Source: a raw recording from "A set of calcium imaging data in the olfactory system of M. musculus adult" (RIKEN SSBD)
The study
The authors use two-photon GCaMP imaging in living adult mice to record sensory neuron cell bodies, their axon terminals in olfactory bulb glomeruli, and mitral/tufted cell dendrites and cell bodies. The collection was made to compare activity during nasal airflow (natural breathing, artificial sniffing or continuous flow) and during odors at several dilutions.

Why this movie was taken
It is one trial (trial 2, field posterior2) of a series testing airflow at different rates, including 50, 200 and 300; here 200, probably mL/min. It shows mitral/tufted cell dendrites in glomeruli of the olfactory bulb. The GCaMP variant is not recorded. Both panels show the same 509 x 509 µm field (1.99 µm per pixel). Left: fluorescence in gray, lightly smoothed. Right: dF/F against the mean of 0-9 s, blurred by 4 µm: black no change, red +30%, yellow +80%, white +150% or more, blue -25%, cyan -50%. There are 104 frames, 0.429 s apart, 0.0 to 44.2 s, as a 3-frame running mean. Airflow onset at about 13 s is inferred, not recorded; its end is unknown. Motion and bleaching are not corrected. Single sniffs cannot be resolved, and fast flicker or banding may be aliasing.

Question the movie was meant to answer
Does calcium signal in mitral/tufted dendrites change during nasal airflow at this rate and, if so, where, when and in which direction?

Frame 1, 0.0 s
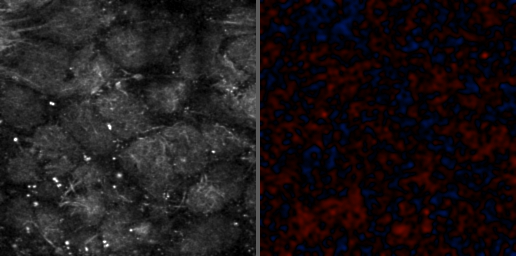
Mitral and tufted cells, the output neurons of the olfactory bulb, fill these rounded glomeruli with their apical dendritic tufts, and their GCaMP reports calcium entering those tufts. The tufts form dim, finely fibrous neuropil balls roughly 40-150 µm across, with a few thicker dendrites running along the darker borders, where unlabelled periglomerular cells and glia probably lie. The compact bright specks are probably autofluorescent or aggregated material rather than active dendrites.

From other work, each glomerulus collects axons from sensory neurons expressing one odorant receptor. Their glutamate, partly relayed by external tufted cells, depolarises the tufts and opens calcium channels, while periglomerular and granule cells inhibit the output neurons. Some sensory neurons also respond to the mechanical force of air, to an extent that differs between receptors, so airflow without added odor could excite some glomeruli (PMC13116878) and, through lateral inhibition or loss of resting drive, silence others. A drop below baseline can appear only where tufts already carry resting calcium.

For now the tufts are at rest, before the inferred airflow. Change from baseline is weak and mottled, crossing glomerular borders as noise would. Only a few glomeruli in the lower part of the field, including a neighbouring group on its left side, sit slightly above their own mean, perhaps from spontaneous or breathing-linked activity.

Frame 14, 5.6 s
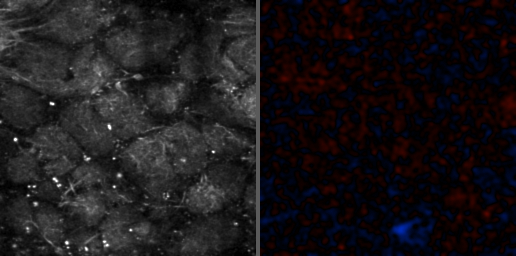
The tufts are not silent before airflow: individual glomeruli drift up and down independently, so "at rest" in the first note was too strong. Around 0.9 s one glomerulus left of centre rises as a unit, its signal filling the tuft and stopping at its border, then falls slightly below its mean by 2.6 s. A small, brighter tuft near the lower edge starts above its mean, drops below it by 3.9 s and stays low to 5.6 s, visibly dimmer in raw fluorescence too. The lower-left group has also lost its early elevation.

Such border-respecting changes suggest shared dendritic activity rather than noise. In other work, external tufted cell bursts, gap junctions and glutamate spillover synchronise the output neurons of one glomerulus. Here the drive is probably spontaneous or breathing-linked, undersampled at this frame rate. The lower tuft's fall could be fading earlier activity, local inhibition or a small focus shift; being below the 0-9 s mean does not itself show inhibition.

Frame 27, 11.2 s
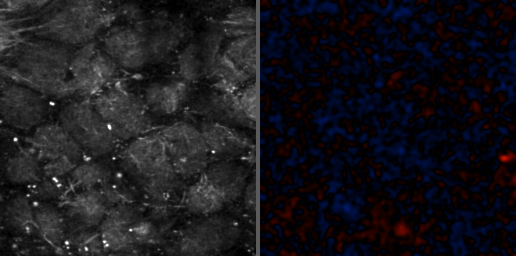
Mitral and tufted cells still show brief, local calcium rises, and the glomeruli are not acting in concert. The dense, fibrous tuft at lower right rises as a unit at 6.4 s, is back near its mean by 7.3 s, dips at 8.6 s, rises again at 9.4 s and fades by 10.3 s. A lower-left glomerulus rises at 6.4-7.3 s and is slightly low at 11.2 s. At 9.4 s a thin process at the left edge brightens with the tuft it appears to enter, as expected if calcium rises in both a dendrite and its tuft.

The small lower tuft recovers from its dip by 7.3 s and remains mildly elevated, which argues against bleaching or lasting suppression but not against focus shift. The compact rise at the right edge at 11.2 s lies on a bright process, so it could be dendritic calcium or slight movement.

These repeated transients probably reflect intrinsic bursting or undersampled breathing-linked input. They set the background that any airflow response must exceed.

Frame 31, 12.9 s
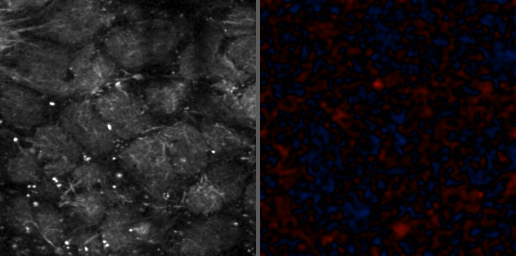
The mitral and tufted cells are still in their unsynchronised background state, with no clear airflow response by 12.9 s, just before the inferred onset. The lower-left tuft remains below its mean throughout and only begins to recover by 12.9 s, so its low phase lasts more than a second. That could be a lull after its 6-7 s rise, or local inhibition. The small lower tuft stays mildly elevated.

A small fibrous tuft right of and above centre rises by about 4-5% at 12.0-12.4 s and is fading by 12.9 s, another brief transient. The right-edge process also returns toward its mean. A compact spot on a bright process between the upper and central glomeruli rises at 12.4-12.9 s, from dendritic calcium or slight movement.

Many central tufts, slightly low at 11.2-11.6 s, drift back to their mean or just above it. This faint, mottled shift ignores glomerular borders, so shared breathing-linked drive, brain movement or noise could explain it.

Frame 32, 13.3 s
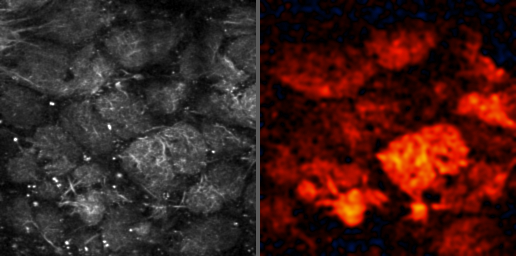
Many mitral and tufted cells now respond together at the inferred airflow onset, the first coordinated event of the trial. Calcium climbs through whole tufts in under half a second, although the running mean blurs exact timing and dilutes the rise. The large central glomerulus, perhaps two abutting ones because a seam divides it, reaches roughly +30 to +80%, and its thicker dendrites stand out in raw fluorescence. The lower-left tuft flips from slightly low to among the strongest, along with processes radiating from it. A small patch below the central glomerulus and a right-edge tuft also rise strongly, while upper and lower-right tufts rise less.

Sharp glomerular borders and unmoved bright specks argue against focus shift. Receptor-specific mechanosensory input, probably amplified by external tufted cells, could explain this selectivity, though trace odor or a breath remains possible. The small lower tuft returns near its mean; this alone does not show inhibition.

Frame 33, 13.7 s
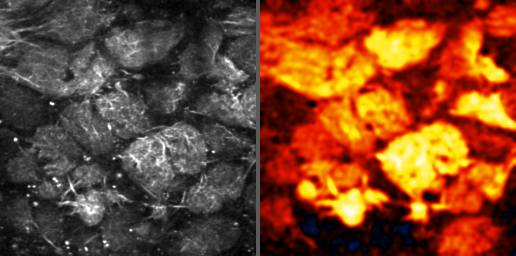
The mitral and tufted response is spreading and strengthening: most glomeruli now carry raised dendritic calcium. The central and lower-left tufts exceed +80%, while the upper and upper-left tufts climb from weak to roughly +50-100%. Two adjoining tufts between the upper-left and central glomeruli, barely active at 13.3 s, now light up separately, and their fibrous dendrites sharpen in raw fluorescence.

These later tufts gain proportionally more than the central one. The running mean would scale a shared step alike, so they probably started later or rose more slowly, perhaps because their sensory drive is weaker or takes longer to engage external tufted cells.

Selectivity persists: a dim left tuft stays near baseline beside strongly active neighbours, and the small lower tuft and its surroundings are slightly below their mean. Lateral inhibition could explain that dip, but it is within earlier fluctuations. A bright speck inside an active tuft shows no rise, supporting its being autofluorescent or aggregated material.

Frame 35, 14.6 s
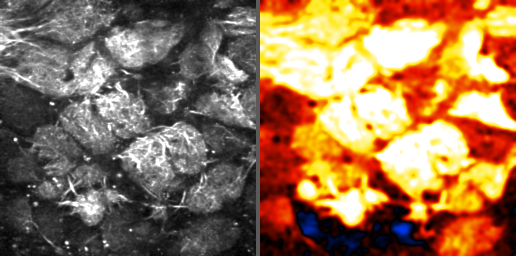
The mitral and tufted response reaches its ceiling about a second after the inferred onset. The central, upper-left and adjoining tufts stand near +120-150% and the upper and right-edge tufts near +175-180%, judged from raw fluorescence because the map saturates. The strong tufts seem still to be climbing from 14.2 to 14.6 s, but the running mean stretches a step over about a second, so calcium probably jumped close to its plateau within the first frame or two. The lower-left and lower central tufts already level off, and the small patch below the central glomerulus peaks around 14.2 s and begins to ease. Glomeruli therefore differ in time course, perhaps through their sensory drive or local inhibition.

The opposite response is also clearer: the small lower tuft and dim neuropil below the lower-left tuft sink together, locally by about 15-23%, and the small tuft fades in raw fluorescence. Lateral inhibition through periglomerular and granule cells could do this as neighbours rise. Loss of spontaneous sensory drive is at least as plausible, because in other work suppressed tufts nearly always also receive less glutamate (PMC8059884). The dim left tuft rises only slightly. The weak rise between glomeruli may be scattered light or fine dendrites.

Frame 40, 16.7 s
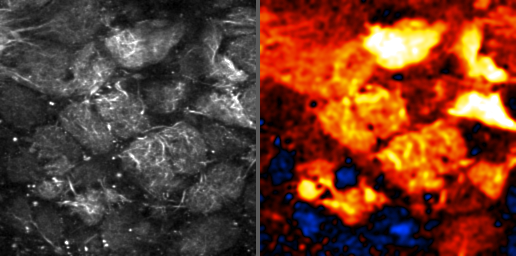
The mitral and tufted response has passed its peak, and glomeruli now separate by how long they hold calcium. One right-edge tuft remains near +145% and the upper tuft near +115% with a stronger core, whereas the central, adjoining and upper-left tufts fall to roughly +40-55%, dimming in raw fluorescence. The persistent tufts peaked only modestly higher in raw fluorescence, about +175-180% against +120-150%, so they really do decay more slowly. The tuft left of the adjoining pair drops to about +20% by 15.9 s and +12% by 16.7 s. Airflow may have ended, but sustained drive in the persistent tufts speaks against that; adaptation of sensory drive or growing inhibition could explain the unequal decay.

One small tuft between the lower-left and central glomeruli reverses: clearly raised at 14.6 s (about +60%), it crosses baseline near 16 s and is 7% below on average, 16% at its lowest, by 16.7 s, beside still-active neighbours. A dim tuft at the left edge also dips. Indicator decay alone should not undershoot, so delayed inhibition from periglomerular or granule cells, or paused spontaneous drive, is likely. The suppressed lower neuropil has not recovered, so its suppression is outlasting the peak of excitation.

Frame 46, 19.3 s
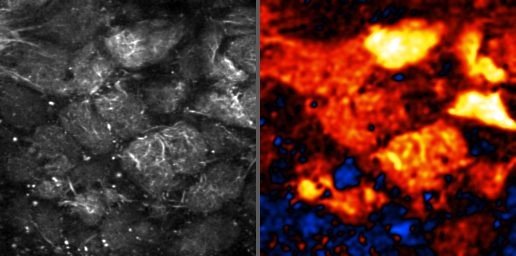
The mitral and tufted response is now decaying at a different rate in each glomerulus, but a shared pulse of fresh drive interrupts the decay. Calcium in the central glomerulus climbs again from about 17.2 to 18.4 s, from roughly +50 to +60% and most clearly along its thick dendrites, while its lower part merely holds. The lower-left tuft rebounds more strongly, from about +23 to +44% by 18.9 s, and the upper and right-edge tufts turn up slightly at nearly the same moment before all ease by 19.3 s. Indicator decay cannot produce a rise, and several tufts turning together points to common input, probably breathing-linked and undersampled, on top of continuing airflow drive.

The adjoining pair levels off briefly and falls after 18.4 s, and the topmost left tuft returns to baseline. The upper and right-edge tufts are only now leaving saturation.

Below the lower-left tuft, dim neuropil sinks more widely by 18.9-19.3 s, and the small reversed tuft stays 10-12% low. The left-edge tuft, however, recovers toward its mean. Suppression therefore also has local timing. The tissue slides by about 1 µm between 15 and 19 s, which can mark fine processes and speck edges but is too small to dim whole tufts; a change in depth could still add to the broader dip.

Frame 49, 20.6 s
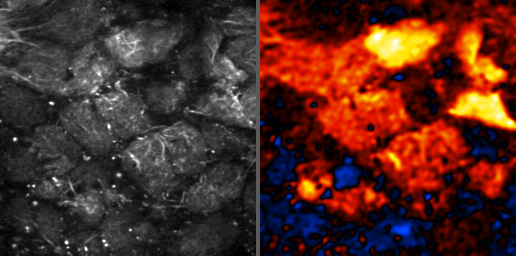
Mitral and tufted tufts keep relaxing at glomerulus-specific rates, but some turn up again before others. The central glomerulus falls over the whole tuft to roughly +20-35%, ending its brief second rise, although one thick dendrite at its left edge stands higher. The upper tuft drops from about +93% at 19.3 s to +74% at 20.2 s, then edges up, and the main right-edge tuft falls to just under +100%.

Both members of the adjoining pair gain calcium by 20.2-20.6 s, the right one most clearly and mainly in its upper part. The upper tuft and the tufts at the upper right turn up with them, while the central, lower-left and main right-edge tufts are still low or falling. Indicator decay cannot explain a rise, and a shared pulse that reaches some glomeruli a frame or two before others fits better than an isolated burst in one tuft. Breathing-linked input, aliased at this frame rate, is the likely source; it does not settle whether airflow continues.

Dim neuropil to the right of the central glomerulus and near the left edge sinks slightly further below baseline, while the small reversed tuft stays low. Inhibition or lost spontaneous drive may therefore persist as excitation wanes, though a slow change in depth could contribute.

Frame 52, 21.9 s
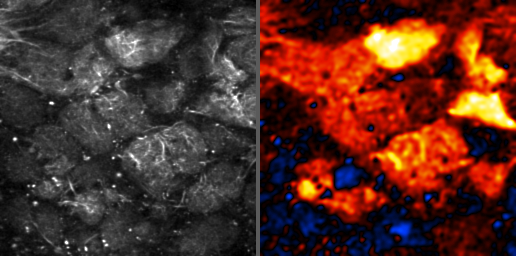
The central glomerulus is driven again: calcium in its mitral and tufted dendrites climbs from 20.6 s to about +43% on average by 21.9 s, and to +90% along the thick dendrites, which also brighten in raw fluorescence. Its lower part gains a similar amount, from about +21 to +30%. This is its second rebound after the onset peak, about 3.5 s after the last, so the tuft is being re-excited rather than simply relaxing.

The rebound is again shared. The upper tuft regains about 10-15% from its 20.2 s low, the right-edge and lower-left tufts rise with the central glomerulus, and the dim tuft beside the pair rises slightly. The adjoining pair, which turned up first, is already falling. Glomeruli that lead and lag by a frame or two around one common pulse fit breathing-linked input, possibly aliased, better than separate drive or mutual inhibition between the pair and the central tuft. Neither the pulse nor its timing shows that airflow continues, but the strong calcium still carried by the upper and right-edge tufts suggests sustained input.

The small reversed tuft and lower neuropil remain below baseline, so suppression persists during the rebound.

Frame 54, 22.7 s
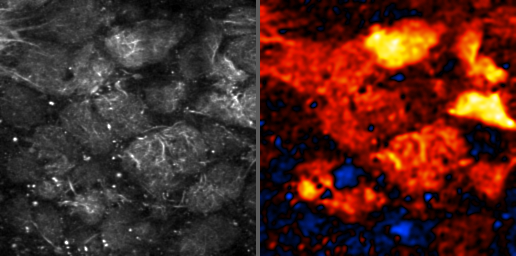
The mitral and tufted cells are between bursts of drive: the second rebound has ended almost everywhere. The central glomerulus falls smoothly over 0.8 s, from about +43 to +34%, and the adjoining pair and the upper-left tufts decline at the same time. The upper tuft loses about a quarter of its signal, from +89 to +67%, while the main right-edge tuft slips from +107 to +99%. Decay of calcium and indicator during a shared lull in input is enough to explain this, and it leaves little reason to think the pair and the central tuft inhibit each other.

The thick central dendrites still stand above the surrounding neuropil. They may simply be less diluted by unresponsive background. The upper and right-edge tufts have stayed above about +50% for 9 s after onset, which favours continuing input over slow indicator decay.

The small reversed tuft and lower tuft remain below baseline without recovering as the rebound fades, so their suppression does not follow the central glomerulus moment by moment.

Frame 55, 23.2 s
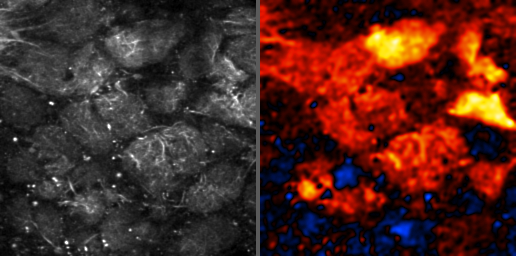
The mitral and tufted cells change little over this 0.4 s, and adjacent time points share raw frames, so small differences carry little weight. Calcium in the central glomerulus slips slightly, from about +34 to +31%, more in its lower part. The adjoining pair has stopped falling and may be marginally higher, but no new burst is evident in either.

The main right-edge tuft is still near +90% and the upper tuft near +60%, and many weaker tufts remain raised about 10 s after onset. In other work, GCaMP variants usually decay within a second or two, so leftover signal from the onset alone is an unlikely explanation. Continuing low-level sensory drive or repeated bursting probably maintains it, although slow focus drift could add to the weaker elevations.

The small reversed tuft, the lower tuft and, more weakly, the dim neuropil right of the central glomerulus remain below baseline. Sustained lateral inhibition or reduced spontaneous drive fits this steady pattern, but the frames do not separate them.

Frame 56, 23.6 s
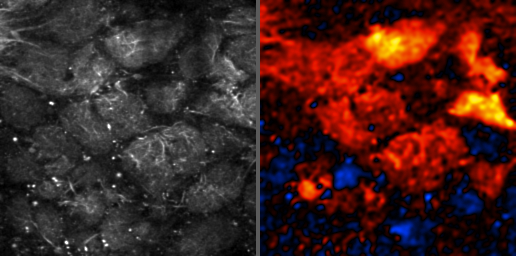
The mitral and tufted cells lose calcium together over this 0.4 s, in a broad fall that follows the slower decline up to 23.2 s. The central glomerulus drops across its whole tuft to roughly +20%, with its lower part nearing baseline, while the thick dendrites fall too but stay highest. The lower-left tuft and the fibrous tuft beside it also decline. The upper tuft falls from about +61 to +48% and the main right-edge tuft from +89 to +66%, though these remain among the strongest.

The dense, fibrous lower-right tuft, near its mean at 23.2 s, now sinks below it over much of its extent, and dim neuropil near the left edge deepens. Tufts that fall below their mean are not simply clearing leftover calcium, so lost spontaneous drive or lateral inhibition probably contributes.

A decline shared by strong and weak tufts suggests a common lull, perhaps between breaths or as airflow weakens. The tissue does not shift further over this step, which argues against sideways movement, but a small focus drift could still add to the broad shift.

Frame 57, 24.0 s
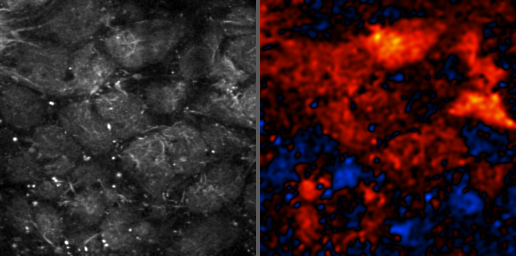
The mitral and tufted cells keep losing calcium together, and the decline reaches hard into the tufts that had held it longest. In 0.4 s the upper tuft drops from about +48 to +31% and the main right-edge tuft from +66 to +40%, a much faster loss than over the preceding seconds. The central glomerulus, adjoining pair and upper-left tufts fade with them to perhaps +10-15%. Loss of shared sensory drive, with calcium and indicator then decaying, explains this best. Airflow may have stopped about 10 s after onset, but a lull between breaths would look similar so far.

One small tuft near the lower-left edge does the opposite: its calcium rises to about +15% across most of its extent, and it brightens in raw fluorescence. It is part of the dim neuropil that sank about 10% below baseline while its neighbours were active, so release from suppression could drive the rise. A spontaneous burst is less likely, because the same tuft rises at this moment in three other trials at this rate. Its rise also argues against a uniform focus shift causing the wider fall.

The small reversed tuft stays about 14% low, near 20% at its lowest, and the lower-right tuft sinks further, so suppression has not lifted everywhere as excitation wanes.

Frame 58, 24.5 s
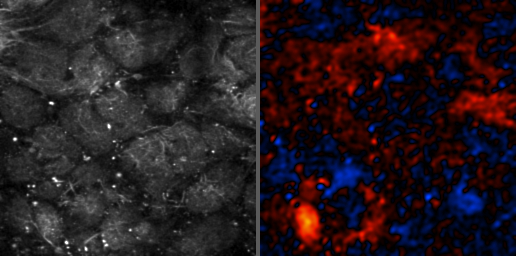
The mitral and tufted cells have now lost most of the excitation that began at 13.3 s. In another 0.4 s the upper and right-edge tufts fall by more than half, to about +12-17%, and the central glomerulus and adjoining pair reach baseline or a faint mottle around it. After some 10 s of elevation, this collapse within about a second resembles calcium and indicator decay once drive stops. Airflow ending near 23.5-24 s is now the favoured reading, and the same collapse at this time in three other trials at this rate makes a chance breathing lull unlikely.

The small lower-left tuft goes the other way, climbing as a unit to about +40%, higher in its core, and visibly brightening in raw fluorescence. Its timing suggests an off-response, perhaps rebound after release from suppression. Because it recurs at the same moment in the other trials, a coincidental spontaneous burst is an unlikely explanation, although the frames do not show the mechanism.

Suppression lifts unevenly: the small lower tuft partly recovers, while the reversed and lower-right tufts stay low and a dim tuft right of the upper one dips slightly further.

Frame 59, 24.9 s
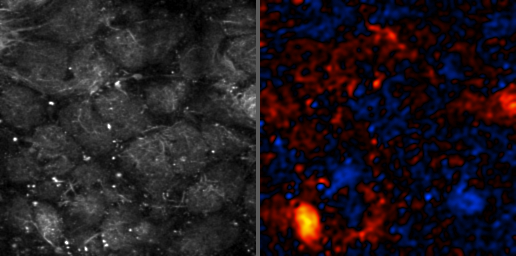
The onset-driven mitral and tufted response has nearly gone, and a different, sparse set of dendrites is now gaining calcium. The upper tuft keeps only a weak residue along its upper margin, and the central glomerulus and adjoining pair lie within a few percent of their means. This continued decay without recovery fits the end of airflow better than a brief lull.

The small lower-left tuft still climbs, to about +55% on average and +75% in its core, so its rise has outlasted the wider collapse by about a second. Rebound after inhibition or return of its own sensory drive would suit that timing. The right-edge region now splits: its inner part keeps fading, while dendrites at the very edge rise from about +10 to +20%, more at their centre. That suggests two glomeruli or separately driven dendrites rather than the single tuft earlier notes described, although local movement of bright processes could contribute.

The reversed and lower-right tufts remain low, so release from suppression is not general.

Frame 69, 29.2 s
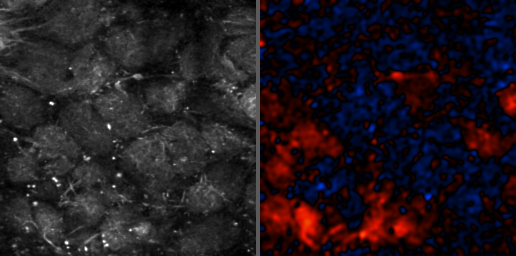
The airflow-driven mitral and tufted response does not return during these 4 s, and the upper tuft's last residue disappears by about 28 s, which strengthens the case that airflow ended near 24 s. Tufts suppressed during airflow are recovering instead: the lower-right tuft returns close to its mean by 27.0 s and the reversed tuft regains nearly all of its loss. The small lower tuft passes its mean to reach roughly +25% and brightens in raw fluorescence. This overshoot fits release from inhibition, though resumed spontaneous drive would look similar.

The small lower-left tuft peaks around 25.5 s at about +60%, then subsides to about +25%, somewhat more in its core, by 29.2 s. That fall is slower than the 24 s collapse, so declining activity probably still feeds it. Neighbouring left-side tufts and one right of the central glomerulus rise weakly.

A process with a swelling, perhaps a dendrite and cell body, brightens above a faintly raised tuft. A nearby bright spot dims, however, and the tissue still lies almost 1 µm from its starting place, so slow drift may contribute there and to the slightly low upper field.

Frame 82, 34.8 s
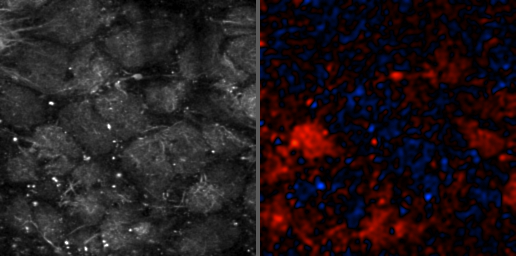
The mitral and tufted cells are settling from the post-airflow rebound into independent background activity. Calcium in the small lower-left tuft falls from about +25% to near its mean by 33.9 s. The small lower tuft peaks around 30.0 s at about +30% and fades to near its mean by 33.5 s before turning up again to about +14%, and the right-edge dendrites lose their elevation between 31.8 and 33.0 s. Excitation after release from inhibition should be transient like this, although spontaneous bursts winding down would look much the same, and the small lower tuft's return shows that its spontaneous activity has resumed.

A fibrous left-side tuft instead rises as a unit by 30.5-30.9 s, eases by 33.0 s and climbs again to roughly +17%, about +25% in its core, by 34.8 s. Its border-limited rises, while several other tufts decline, suggest renewed external tufted bursting or breathing-linked input rather than focus drift. The process above the faint tuft hardly changes, so its elevation may be partly drift.

The central and upper tufts stay near their means, further supporting the end of airflow. Dim neuropil below the fibrous tuft remains slightly low; lasting inhibition, reduced spontaneous drive or drift could hold it there.

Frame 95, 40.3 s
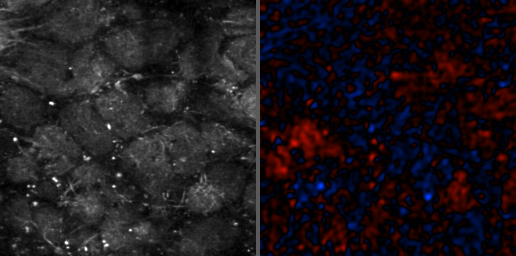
The mitral and tufted cells are back in background activity, with a few tufts gaining and losing calcium repeatedly. The fibrous left-side tuft falls from about +17% to +5% by 37.8 s, rebuilds as a unit to about +13% by 39.5 s and eases again. With its 30.5-30.9 s rise, its peaks lie roughly 4-5 s apart. Slow recurrent bursting could do this, as could breathing close to the frame rate, which would alias into a slow beat.

The dim tuft right of the upper one rises by 35.6-36.5 s, fades at 37.8 s and partly recovers, so at 37.8 s many tufts dip together. A shared lull in input fits, but a brief focus shift is possible. The swollen process seeming to lead into that tuft is bright during the dip and weaker when the tuft rises, so its elevation is not tied to the tuft's calcium and may be drift.

The small lower tuft and its neighbours lose most of their elevation, ending the post-airflow rebound. The dense lower-right tuft, suppressed late in airflow and at its end, rises modestly as a unit by 40 s, showing its spontaneous drive has returned.

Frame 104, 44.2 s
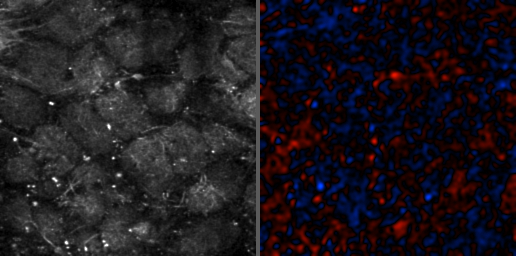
The mitral and tufted cells end the trial in sparse, independent background activity, with no second coordinated response. A tuft at the lower-left edge gains calcium from 41.2 s, peaks near 43 s as a unit at about +13%, some +20% in its core, and fades by 44.2 s. It is the immediate neighbour of the tuft that rose at airflow end, which stays within about 1-2% of its mean throughout, so that earlier off-response does not recur without a network-wide change. The fibrous left-side tuft eases, briefly rallies at 42.5-43.3 s, then approaches its mean. That rally comes about 3.5 s after its 39.5 s peak, so its recurrence is only loosely regular. The dim tuft right of the upper one fades after 42.5 s, while the swollen process beside it stays bright, so drift remains possible there. Part of the neuropil near the lower-left processes dips slightly.

Overall, this trial supports a widespread but glomerulus-specific rise at about 13 s, with fewer tufts falling, and decay near 24 s. Airflow is the likely cause, since the same sequence recurs in three other trials at this rate, but its timing is unrecorded; lateral inhibition remains inferred.

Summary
Mitral and tufted cells send apical dendrites into glomeruli, where sensory axons excite them and periglomerular and granule cells can inhibit them; GCaMP reports the resulting dendritic calcium. Until about 13 s, single tufts rose and fell independently by about 10%, probably through intrinsic bursting or undersampled breathing input. At 13.3 s many tufts rose together, and by 13.7-14.6 s most were active, several near +150% or above. The tufts then diverged. The upper and right-edge tufts stayed high, while the central glomerulus decayed, with rebounds near 18.4 and 21.9 s that most strong tufts shared within a frame or two. A small tuft between the lower-left and central glomeruli reversed from about +60% to 7-14% below baseline from 16.7 s, and the small lower tuft sat about 20% low. Excitation collapsed between 23.6 and 24.9 s, as expected if sensory drive stopped. A lower-left tuft that had been about 10% low then rose, peaking near 25.5 s at about +60%, and other suppressed tufts recovered. By 44.2 s the central and upper tufts lay near baseline, with only weak local activity remaining.

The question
Largely answered for this rate. Dendritic calcium clearly changes from 13.3 s: it rises in most glomeruli, most strongly in the central, upper, upper-left, lower-left and right-edge tufts (13.7-14.6 s). Fewer areas fall, mainly the small lower tuft, the reversed tuft and nearby dim neuropil (14.6-23.6 s). The rise fades by 24.5-24.9 s. Three other trials at this rate repeat the same tufts, signs and times to within about a frame or two at onset and offset. The tissue shifts by about 1 µm from 15 s and stays shifted, too little and too lasting to explain whole-tuft changes that end at 24 s. The link to airflow is therefore strong but indirect, because valve timing and breathing are unrecorded. One trial at 50 gave a similar peak, but the central tuft was back at baseline by about 18 s, and one at 300 held its calcium higher, so rate may set how long the response lasts rather than its first size. Force is not separated from trace odor. Falls do not prove inhibition: in other work, suppressed mitral/tufted calcium usually came with reduced glutamate input (PMC8059884).

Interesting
1. *Glomeruli hold the response differently.* The upper and right-edge tufts stayed high for about 10 s, while the central one faded faster, although the initial peaks differed only modestly. This could mean different adaptation of sensory input or different local inhibition. I am confident of the difference, which recurs across trials, but not of the cause. Test: image sensory axon terminals and mitral/tufted tufts in the same glomeruli, with respiration recorded at faster frame rates.

2. *One tuft switched from excited to suppressed.* It fell below baseline by 16.7 s while neighbours stayed active, and did so in every trial compared. Delayed inhibition could do this, but in the 50 trial it stayed low until about 24 s after the strongest neighbours had returned to baseline, so lost spontaneous drive is a serious alternative. Test: image glutamate and calcium in the same tuft, and repeat with local GABA receptor blockade.

3. *A lower-left tuft rose as the others collapsed.* It was suppressed during airflow, rose at 24.0-25.7 s in all four trials at this rate, and did not rise again late in this one. In the 50 trial it began rising from about 18 s and jumped again at 24 s, when most tufts were already quiet. I am fairly confident of an off-response tied to airflow end; rebound and resumed sensory drive both remain possible. Test: vary airflow duration, logging valve timing, and ask whether the rise follows offset.

